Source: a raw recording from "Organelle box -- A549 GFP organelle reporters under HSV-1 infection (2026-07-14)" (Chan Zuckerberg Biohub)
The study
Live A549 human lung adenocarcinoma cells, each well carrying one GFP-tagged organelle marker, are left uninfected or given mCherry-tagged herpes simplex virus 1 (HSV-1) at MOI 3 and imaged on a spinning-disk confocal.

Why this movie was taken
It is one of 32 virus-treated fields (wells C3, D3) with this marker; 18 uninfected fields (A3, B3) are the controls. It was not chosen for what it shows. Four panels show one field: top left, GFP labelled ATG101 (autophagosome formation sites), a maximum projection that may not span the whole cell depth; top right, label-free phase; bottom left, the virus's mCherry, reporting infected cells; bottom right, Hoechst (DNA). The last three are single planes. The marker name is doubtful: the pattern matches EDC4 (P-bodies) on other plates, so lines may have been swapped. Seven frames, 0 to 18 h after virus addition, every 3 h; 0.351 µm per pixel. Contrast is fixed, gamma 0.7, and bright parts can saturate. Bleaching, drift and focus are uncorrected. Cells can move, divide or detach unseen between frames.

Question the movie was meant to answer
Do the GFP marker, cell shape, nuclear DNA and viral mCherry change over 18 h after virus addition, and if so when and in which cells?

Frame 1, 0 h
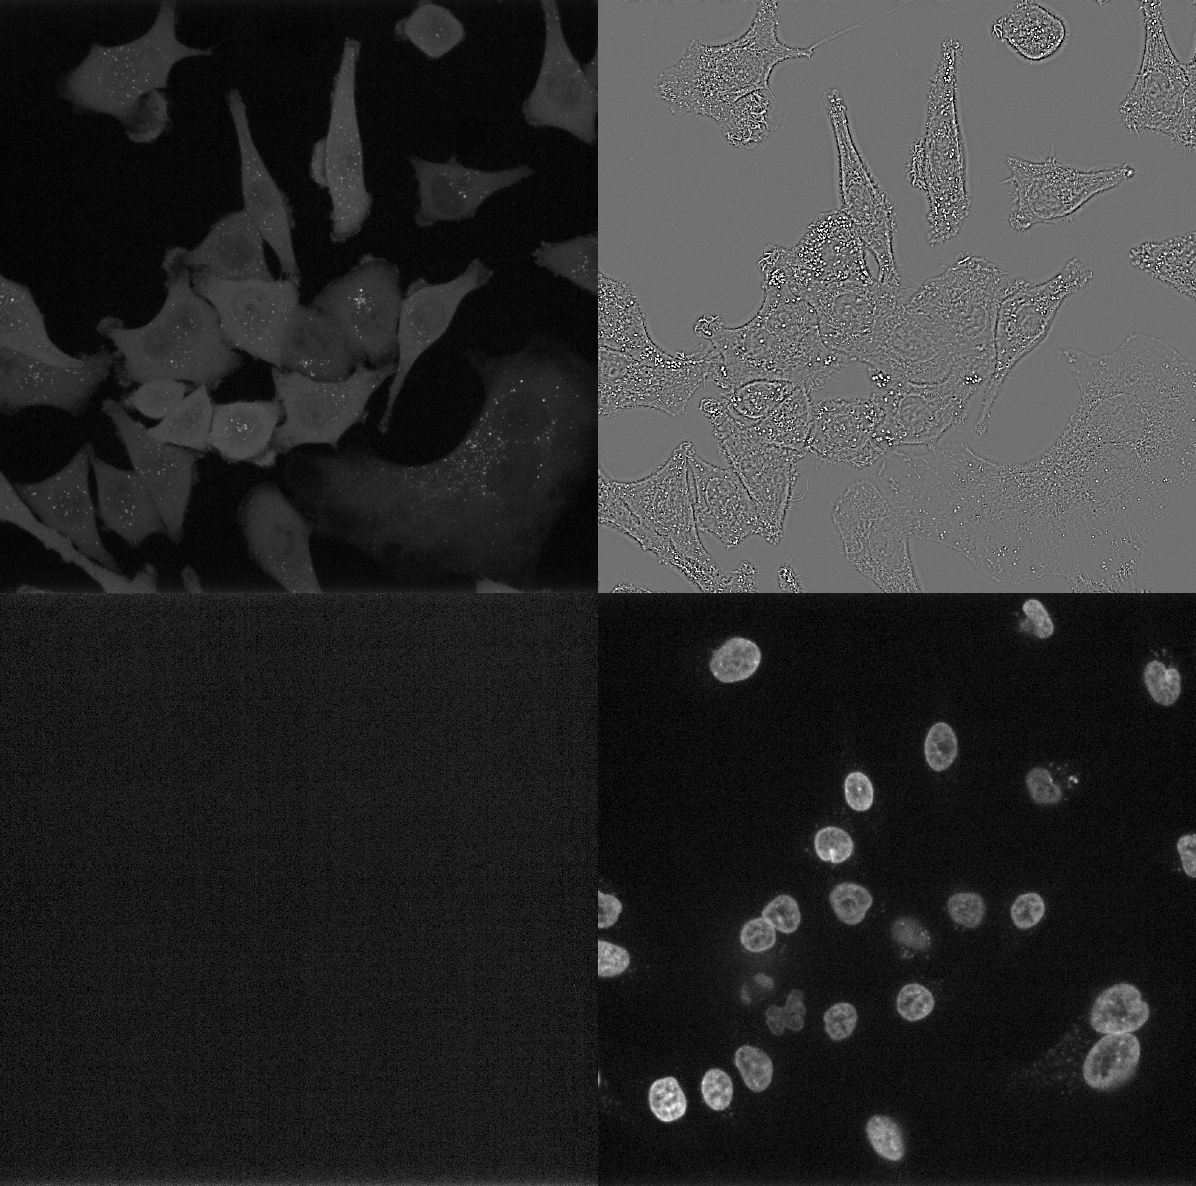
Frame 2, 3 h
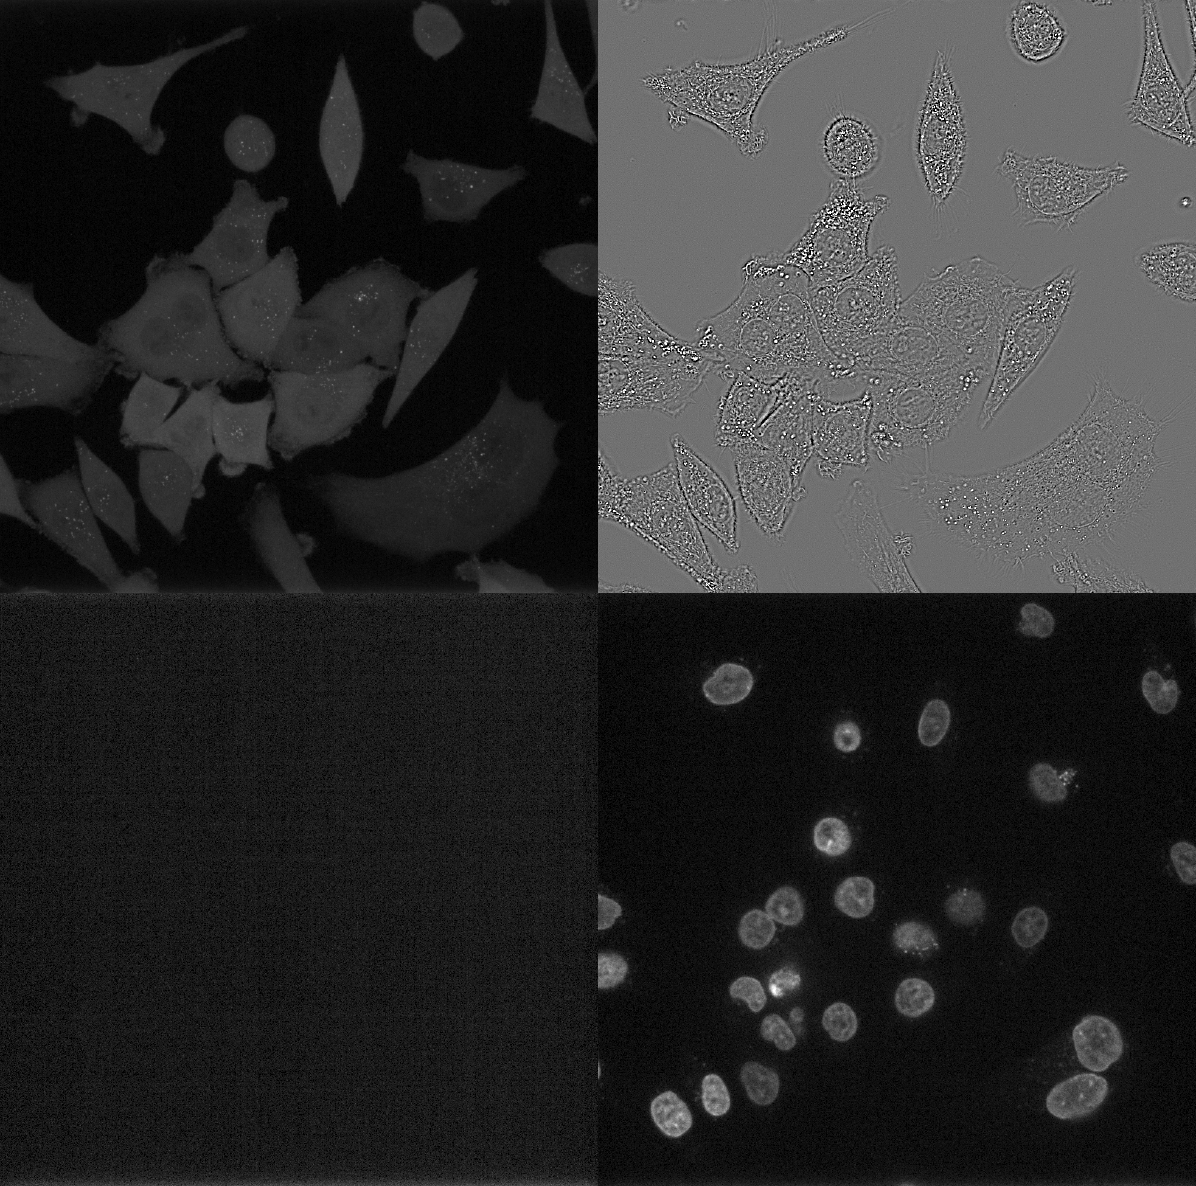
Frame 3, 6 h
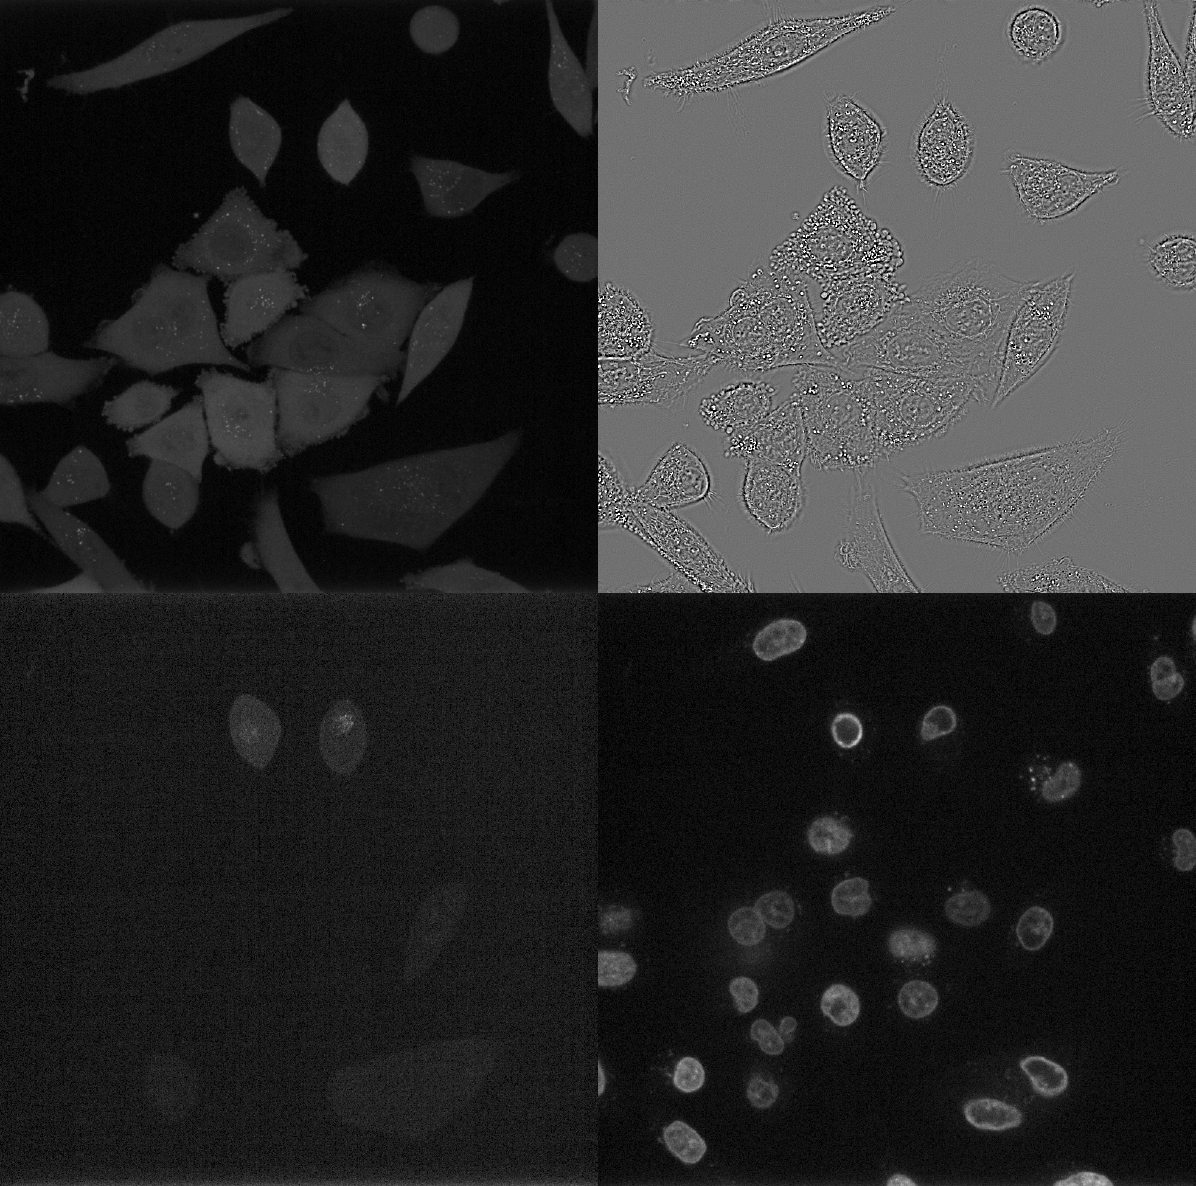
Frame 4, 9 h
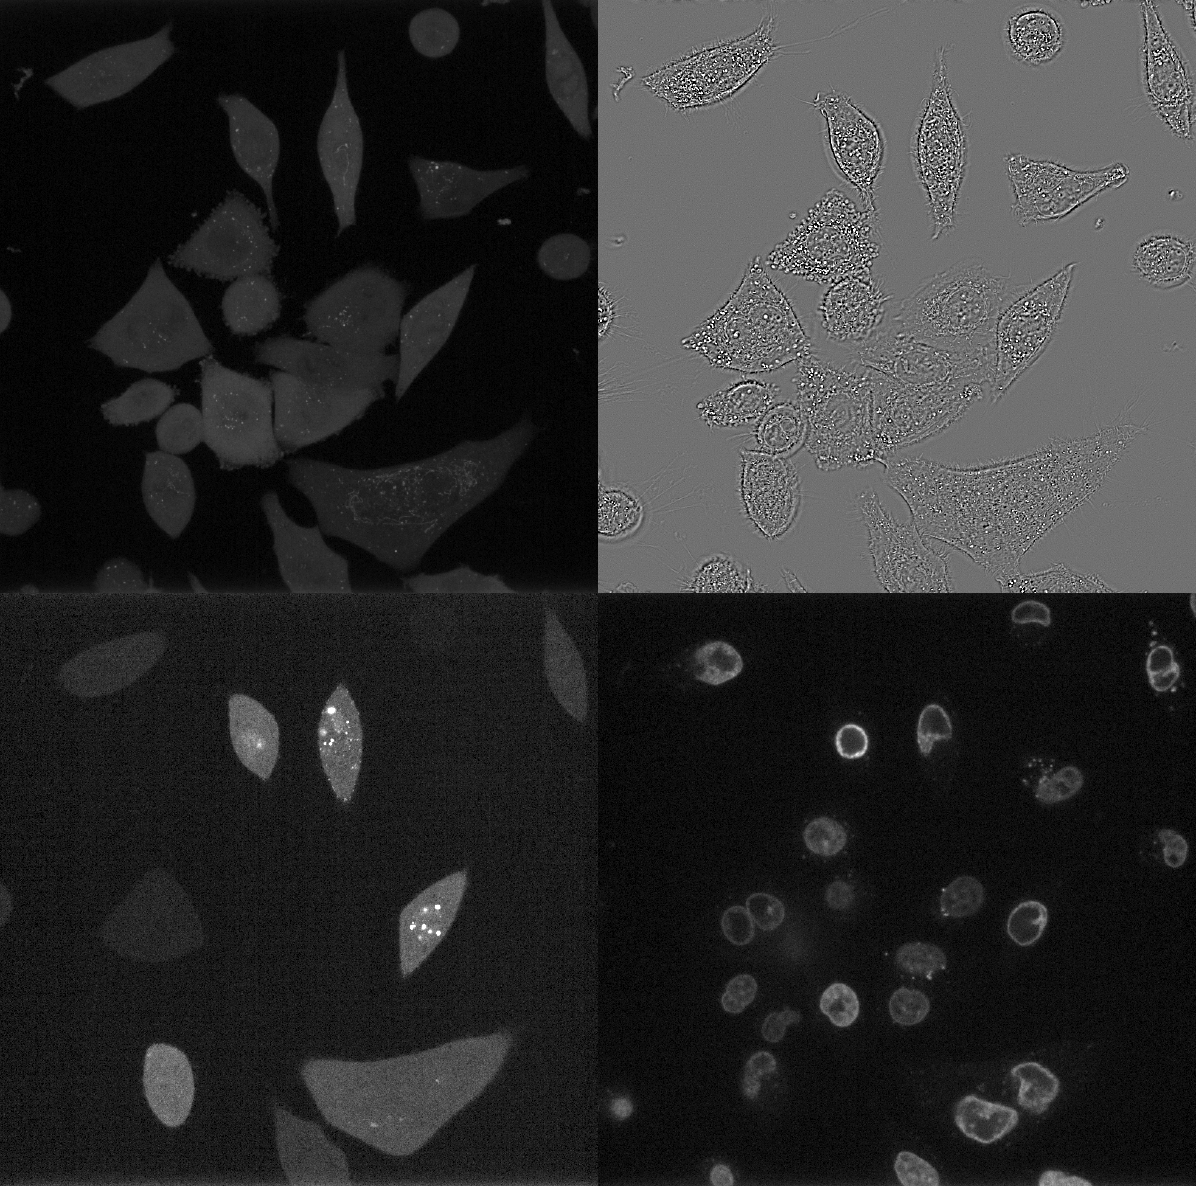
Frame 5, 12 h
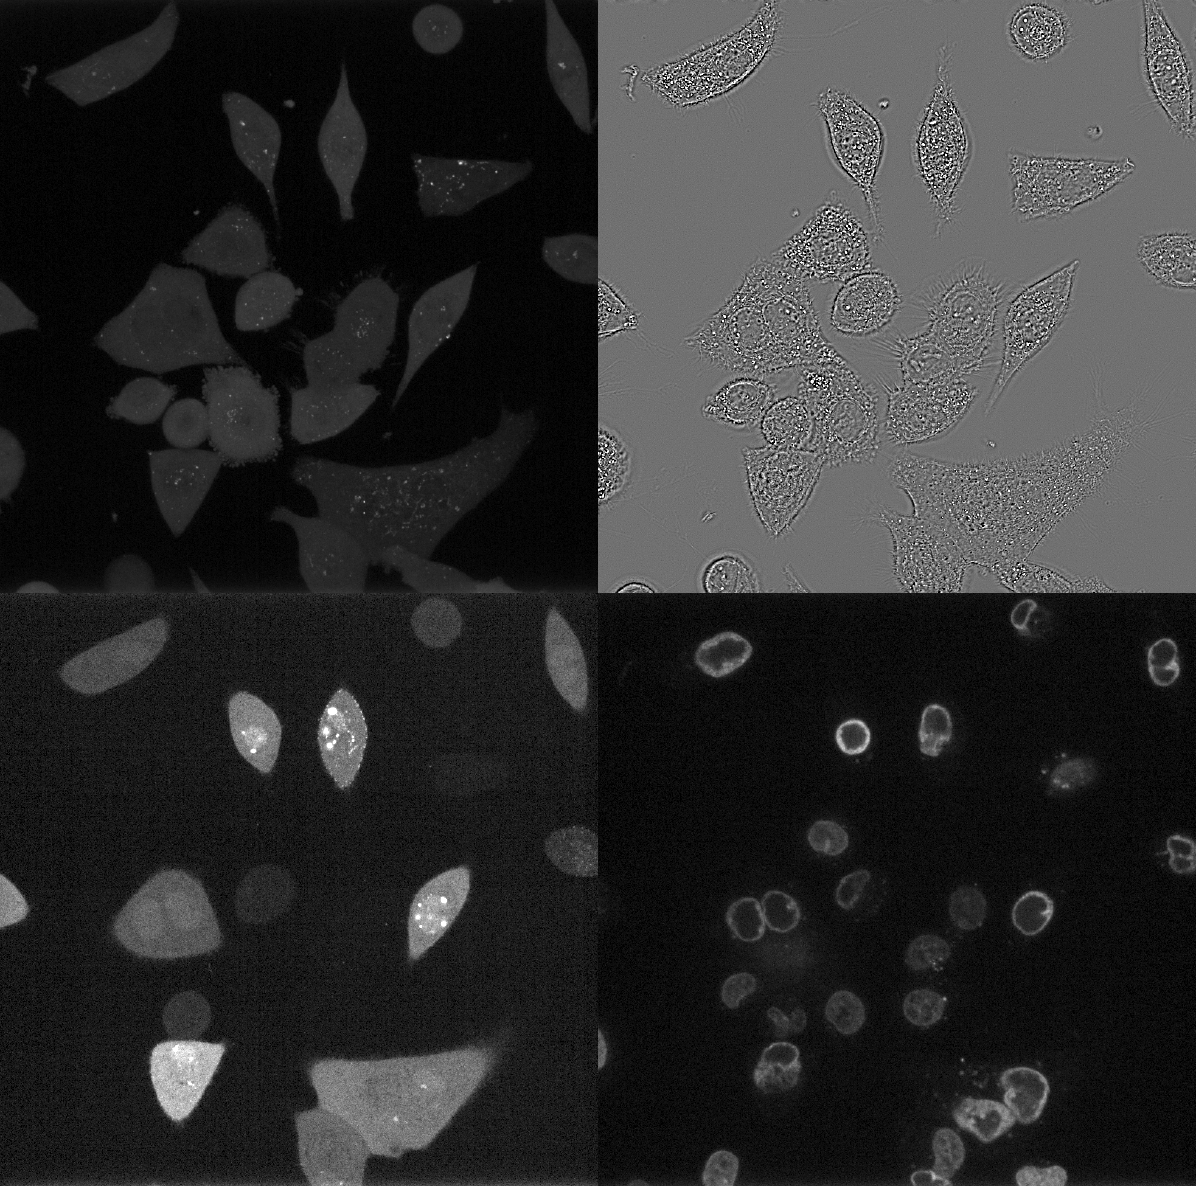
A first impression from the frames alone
DNA moves to the nuclear rim before viral mCherry is clearly detectable. Seen: the left compact cell has a DNA ring at 3 h with mCherry at background, then is among the first cells lit at 6 h. The upper-margin rounded cell has a crescent rim at 9 h with barely any mCherry and is clearly positive at 12 to 15 h. Known: replication compartments displace host chromatin, usually from about 4 h, and late proteins follow DNA replication. Inference: label-free-of-virus DNA shape may flag infection about one frame (3 h) before the reporter. A ring at 3 h is early for a full replication compartment, so rounding or focus could contribute there.

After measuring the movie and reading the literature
DNA does not move ahead of viral glow
In herpes-infected lung cells the DNA is pushed to the edge of the nucleus, but in 51 of 54 tracked nuclei showing both changes the viral glow could be measured in the same three-hour frame or an earlier one, so at this time resolution DNA shape gave no general advance warning.

HSV-1 builds replication compartments that push host DNA against the nuclear envelope. The first reader proposed that the rim pattern precedes viral mCherry by about one 3 h frame. The pattern is real; the lead is not supported. The decisive tests of cause (ICP4/ICP8 staining, replication inhibitors) and of order within 3 h cannot be run on these data.

Neither named cell shows the lead. The left compact cell at 3 h is rounded with a hollow-looking nucleus (rim/centre 1.14) and background mCherry; its true ring (4.66) appears at 6 h with mCherry 27.9 grey units up. The upper-margin cell has a ring at 9 h, but mCherry is then 5.86 above background with null SD 0.60; at 6 h it has neither.

I segmented and tracked nuclei in four infected and two control fields. Rings were 4 of 538 control nucleus-frames and 31-62% of nuclei in the last infected frames. With an mCherry cut matched to that false-positive rate, 54 tracks showed both events: mCherry first 15, same frame 36, ring first 3. The sharpest nuclei gave 9/27/2. One field, D3_13, supplied 9 of the 15 and all 3 ring-first tracks, so I do not claim that mCherry generally leads.

The last frame before mCherry onset was no more marginalized than earlier frames or controls (0.64 against 0.66 and 0.67), while the onset frame fell to 0.37, so the measure detects the change. The p values pool nuclei and ignore clustering.

Evidence on the other side: with an insensitive cut of 10 the order is 10/34/11, and 0/10/3 in the main movie. At 2-4 grey, overlapping control autofluorescence, 26% of nucleus-frames are ringed. D3_13 tracks 21 and 27 have clear rings at mCherry about 3, and D3_6 track 23 rings at 2.7 in its last frame. A short lead in a minority remains possible.

The GFP projection cannot cause this, as Hoechst and mCherry are single planes. Single-plane focus can delay ring scoring, and the fixed display hides dim mCherry, which explains the upper-margin cell. Fields within a well may overlap; there are only two infected wells.

The biology is known: live Hoechst imaging with EYFP-ICP4 virus showed chromatin moving to the rim concurrently with compartment enlargement (PMC6832731), and mCherry onset varies by more than 3 h between cells (PMC5671993). What remains new is only this onset count in A549 cells. The record names no reporter promoter, so its kinetic class is unknown.

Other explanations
1. A real lead in a minority. For: D3_13 tracks 21 and 27, sharp rings with guarded mCherry 3.1 and 3.0 then 59 and 64 one frame later; D3_6 track 23 rings in its last frame at 2.7 with no later frame to check. Against: 3.0 is near the control 95th percentile (2.7), so mCherry may be faintly present; D3_13 track 3 is borderline; C3_4 track 19 (ring only) is out-of-focus debris or an identity swap. About 10%.
2. Reporter leads the ring. For: 15 against 3 at the matched cut; 9 against 2 among the sharpest nuclei. Against: 9 of 15 come from one field, several examples are blurred or rounded at onset (D3_13 tracks 5, 30, 32), and the order turns to 10 against 11 at cut 10. Possible, not claimed.
3. Rounding or focus makes hollow nuclei. For: left cell at 3 h, rounded with total Hoechst halved (whole-field Hoechst also dimmed); two rounded or hollow control nuclei scored as rings early or late among the 4/538. Against as a general cause: controls rarely ring. For that one cell about 70%; an early small replication compartment is the alternative.
4. Apoptotic rim condensation. Against: ringed nuclei stay intact for hours with rising mCherry. No death marker was imaged. About 3%.

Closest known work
Nearest: PMC6832731 (opened, passages): live Hoechst-stained Vero cells with EYFP-ICP4 HSV-1, MOI 5, 10 min intervals; foci at 2 hpi, larger compartments around 4 hpi, chromatin moved to the rim as they expand ('concurrent processes'). Same: live Hoechst marginalization against a viral fluorophore. Differs: Vero and B cells, ICP4 rather than a cell-filling reporter. Left as new: only the onset count for this reporter in A549 cells, a null result.
PMC5671993 (opened, passages): mCherry-NLS HSV-1 from the CMV promoter, Hoechst-tracked Vero cells; onset varies by more than 3 h. No chromatin shape analysis in the passages read.
PMC7948757 (opened, passages): eYFP-ICP0/gC-mCherry stages; cites chromatin displacement, no timing against the reporter in the passages read.
PMC13757682 (opened, passages): 2026 review, marginalization with compartment growth.
PMC8402812 (opened, passages): cites Andriasyan 2021 (iScience), deep learning predicting infection by microscopy; that paper was not found, a lead only.
PMC5378911, PMC5473834, PMC8673650: abstracts only, marginalized chromatin and capsid egress.

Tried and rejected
Rim score as early predictor: no pre-onset shift. One fixed mCherry cut: replaced by four cuts, two ring definitions and a cut matched to control false positives. Neighbour bleed and blur as causes of the order: guarded mCherry and sharpness filters leave the matched-cut order unchanged (15/36/3, 14/31/3, 9/27/2). Mitosis of the left cell: no condensed or paired chromosomes seen, but unseen events between frames cannot be excluded.
Processing: Hoechst and mCherry are single planes, so the GFP maximum projection cannot produce rings or lit cells; a single plane can miss or delay a ring. Resizing, gamma 0.7 and fixed contrast can hide dim mCherry from the eye and did contribute to the claimed lead. Gamma was inverted for Hoechst ratios; mCherry stays in display grey. 3 h sampling makes ties inevitable. Saturation in Hoechst is negligible.
Not run: inhibitors, ICP4/ICP8 staining, the remaining fields. Tracking was automatic; exceptions were inspected, not corrected.

